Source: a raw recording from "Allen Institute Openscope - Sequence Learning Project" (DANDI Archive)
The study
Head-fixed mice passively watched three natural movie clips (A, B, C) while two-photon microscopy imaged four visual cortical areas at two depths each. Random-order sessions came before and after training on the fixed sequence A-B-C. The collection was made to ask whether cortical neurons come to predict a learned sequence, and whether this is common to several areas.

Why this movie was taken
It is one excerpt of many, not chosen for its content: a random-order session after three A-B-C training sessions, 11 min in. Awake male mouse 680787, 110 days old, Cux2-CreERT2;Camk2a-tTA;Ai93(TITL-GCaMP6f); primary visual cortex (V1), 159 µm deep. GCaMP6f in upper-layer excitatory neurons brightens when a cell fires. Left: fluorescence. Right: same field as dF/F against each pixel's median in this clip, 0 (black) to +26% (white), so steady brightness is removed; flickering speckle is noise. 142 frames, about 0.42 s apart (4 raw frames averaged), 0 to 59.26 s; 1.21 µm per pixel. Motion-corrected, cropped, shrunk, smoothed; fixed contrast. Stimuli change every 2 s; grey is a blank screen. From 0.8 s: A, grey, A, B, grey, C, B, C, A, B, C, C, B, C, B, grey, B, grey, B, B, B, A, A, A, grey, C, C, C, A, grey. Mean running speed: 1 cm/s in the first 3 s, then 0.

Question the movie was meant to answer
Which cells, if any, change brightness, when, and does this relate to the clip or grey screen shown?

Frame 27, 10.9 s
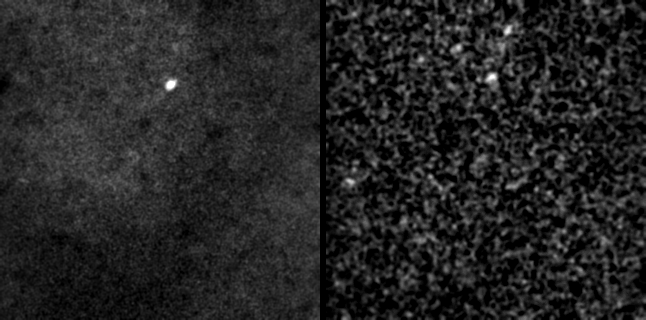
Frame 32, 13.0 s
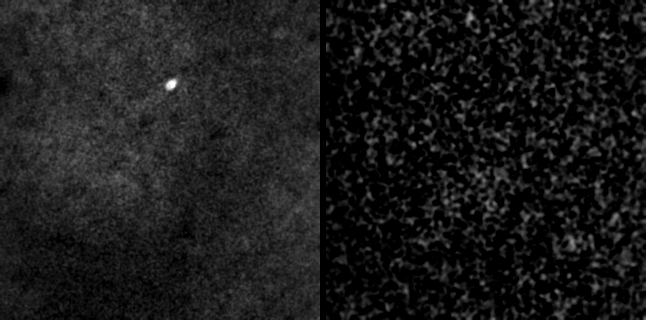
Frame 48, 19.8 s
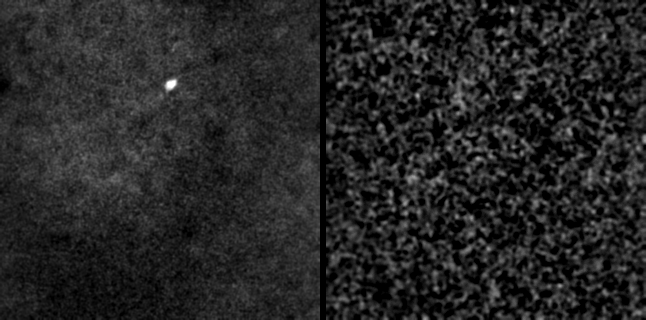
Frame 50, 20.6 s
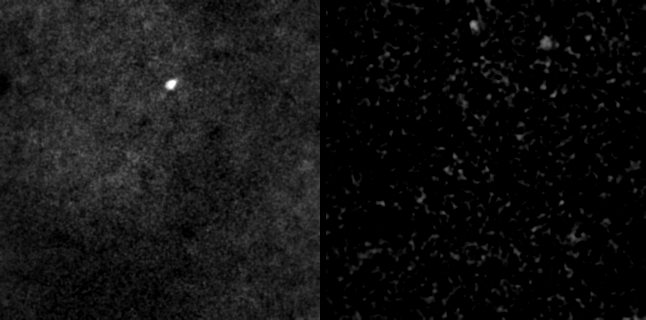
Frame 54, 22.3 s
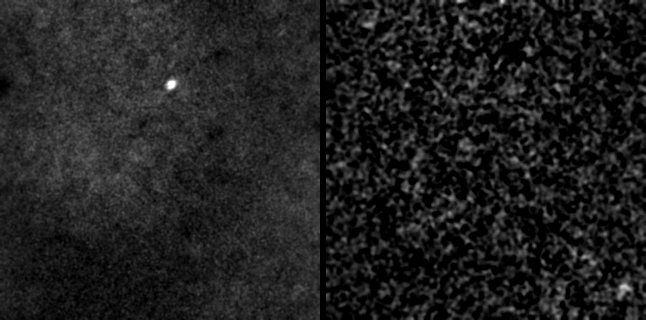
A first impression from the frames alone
A layer 2/3 neuron repeatedly fires in the closing scenes of clip B, with stable timing and variable size. Seen in the movie: the same position brightens about 1.4 to 2.1 s into B at 8.4, 14.7, 30.7, 34.5, 40.3 and 42.4 s, weakly at 38.7 s and marginally at 20.2 s. It has no clear event in A, C or grey. It responds after A, C, grey and B, so the current scene is a better explanation than the preceding clip. Its two trained A-to-B transitions gave opposite results (clear at 8.4 s, marginal at 20.2 s), so expectation does not obviously set its size. Fixed timing with changing size suggests a stable visual drive whose spike output varies with local state or adaptation (inference).

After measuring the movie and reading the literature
One visual neuron marks one movie moment
One cell in a mouse's visual cortex lit up near the end of movie clip B on all nine showings in this minute and in none of 21 other clip or blank periods; a cell at the same place did so on 3 or 4 of 11 showings two weeks earlier, before the clip order was trained, but on none of 8 one week earlier, so it is probably an on-and-off response to what is on screen rather than a learned prediction.

One V1 cell brightened late in clip B on 9 of 9 presentations in this minute, by 9-50% (noise 2.8%), while in 21 A, C or grey periods the same window never exceeded 4.6%. The first reader's list was short by one event (26.5 s), and the distance to the bright body is 164, not 125 µm. Three of the nine are weak, under 10%.

The event is a soma-sized disc at a constant place, survives neuropil subtraction and is unrelated to motion or brightness measures. It is the best of all pixels for late-B selectivity, 3.57 against a whole-field null maximum of 1.72. Four-frame averaging limits timing to 0.42 s but cannot create clip selectivity; a one-minute excerpt can overstate reliability.

Centroids average about 1.8 s after onset, sd 0.12 s. Whether firing precedes B's offset is sure in only 4 of 9 trials if labels mark frame starts, 8 of 9 if centres; A and C offsets evoke nothing. Sizes vary well beyond noise with no detectable dependence on order, predecessor or brightness (n = 9). State and adaptation are untested.

The test that matters is another day. Two other movies of this mouse register to this field. Fourteen days earlier, with no training on record, the mapped position fired late in B on 4 of 11 presentations, 3 of 11 with a recentred disc. Only 0.7% of windows in that field do as well. If it is the same cell, which is inferred, the response cannot be learned anticipation of C. Against stability, seven days earlier it was silent, 0 of 8. I first suspected a plane mismatch, but that movie shares 10 of 20 clip-locked hits with the pre-training movie in which the cell was active, so a real non-response is plausible. Of 12 main-movie hits, 6 repeat in the pre-training movie and 1 in the middle one.

Such cells are ordinary: all five other movies contain clip- and time-locked cells. Xia et al. (PMC8397750) describe sparse V1 L2/3 movie episodes, stochastic across trials, fixed in time and unstable in gain across weeks, which fits a cell that is strong on one day, partial on another and silent between. About 97% of V1 cells have movie-fields (PMC10619982).

Verdict: observation confirmed; sensory drive supported, by inference; kind known. The claim covers one cell. The rise in reliability after training rests on that selected cell, is confounded by depth, session time and drift, and is contradicted by the silent post-training day. Full sessions with eye tracking would settle it.

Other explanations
1. Learned anticipation of C: about 3%. For: the peak lies just before the trained B-to-C change. Against: a matching late-B event exists with no training on record. If that spot were a different cell this rival would regain weight.
2. Size set by the preceding clip (expectation or error): about 3%. A-to-B gave 24.7 and 8.8%; C-to-B 25.2, 8.8 and 50.3%; grey-to-B 13.7 and 9.9%; B-to-B 12.7 and 11.8%. No consistent order, n = 2-3 per class, so weakly tested.
3. B-offset response: about 3%. First above-noise frames lie wholly inside B in 8 of 9 trials if time labels mark frame centres, but in only 4 of 9 if they mark frame starts. Offset cannot explain at least those four, nor why A and C offsets evoke nothing.
4. Eye movement or pupil change locked to the clip: about 5%; no eye data. Running was 0 after 3 s.
5. Motion, focus, neuropil, processing or chance: under 1%. Averaging four raw frames and smoothing blur time and space and limit timing to 0.42 s, but cannot make one spot follow one clip; the trace uses the left panel, not the dF/F display. The one-minute excerpt could exaggerate 9/9 reliability.

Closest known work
PMC8397750 (Xia et al. 2021; opened), the nearest: same: V1 L2/3 excitatory cells give sparse, well-timed episodes to repeated natural movies, stochastic across trials, stable in time but unstable in gain across weeks. Differs: 30 s movie, GCaMP6s, population scale, weekly sessions; no shuffled 2 s clips or A-B-C training. It accounts for what is seen here; all that is left is one example in a new design.
PMC8397766 (companion on drift; opened, a check, passages only): same: V1 movie responses drift across sessions. Differs: compares gratings with movies.
PMC10619982 (Purandare and Mehta 2023; opened, a check, passages only): same: about 97% of V1 cells have movie-fields. Differs: electrophysiology.
PMC7018721 (abstract only): sparse reliable V1 cells, static images.
PMC10849505 (abstract only): sequence timing expectation in V1 L2/3, the alternative not supported for this cell.

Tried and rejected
Motion, focus and global brightness (no correlation); neuropil; chance selection; size explained by order, predecessor or field brightness (nothing found, n = 9).
My first excuse for the silent day, a mismatched plane, is weakened. Main and rec_16014788 share little (1 of 12 main hits repeat there; activity-map correlation 0.02), but rec_16014725 and rec_16014788 share 10 of 20 clip-locked hits, and the cell was active in rec_16014725. A true non-response that day is therefore plausible; a plane difference is not excluded.
Cross-day control: 6 of 12 main hits repeat in rec_16014725 (p < 0.05, overlapping time bins), so the registration does find repeating cells, and this one is not unique. In reverse only 4 of 21 do, and of the 8 late-B hits of rec_16014725 mappable into the main movie, 2 repeat.

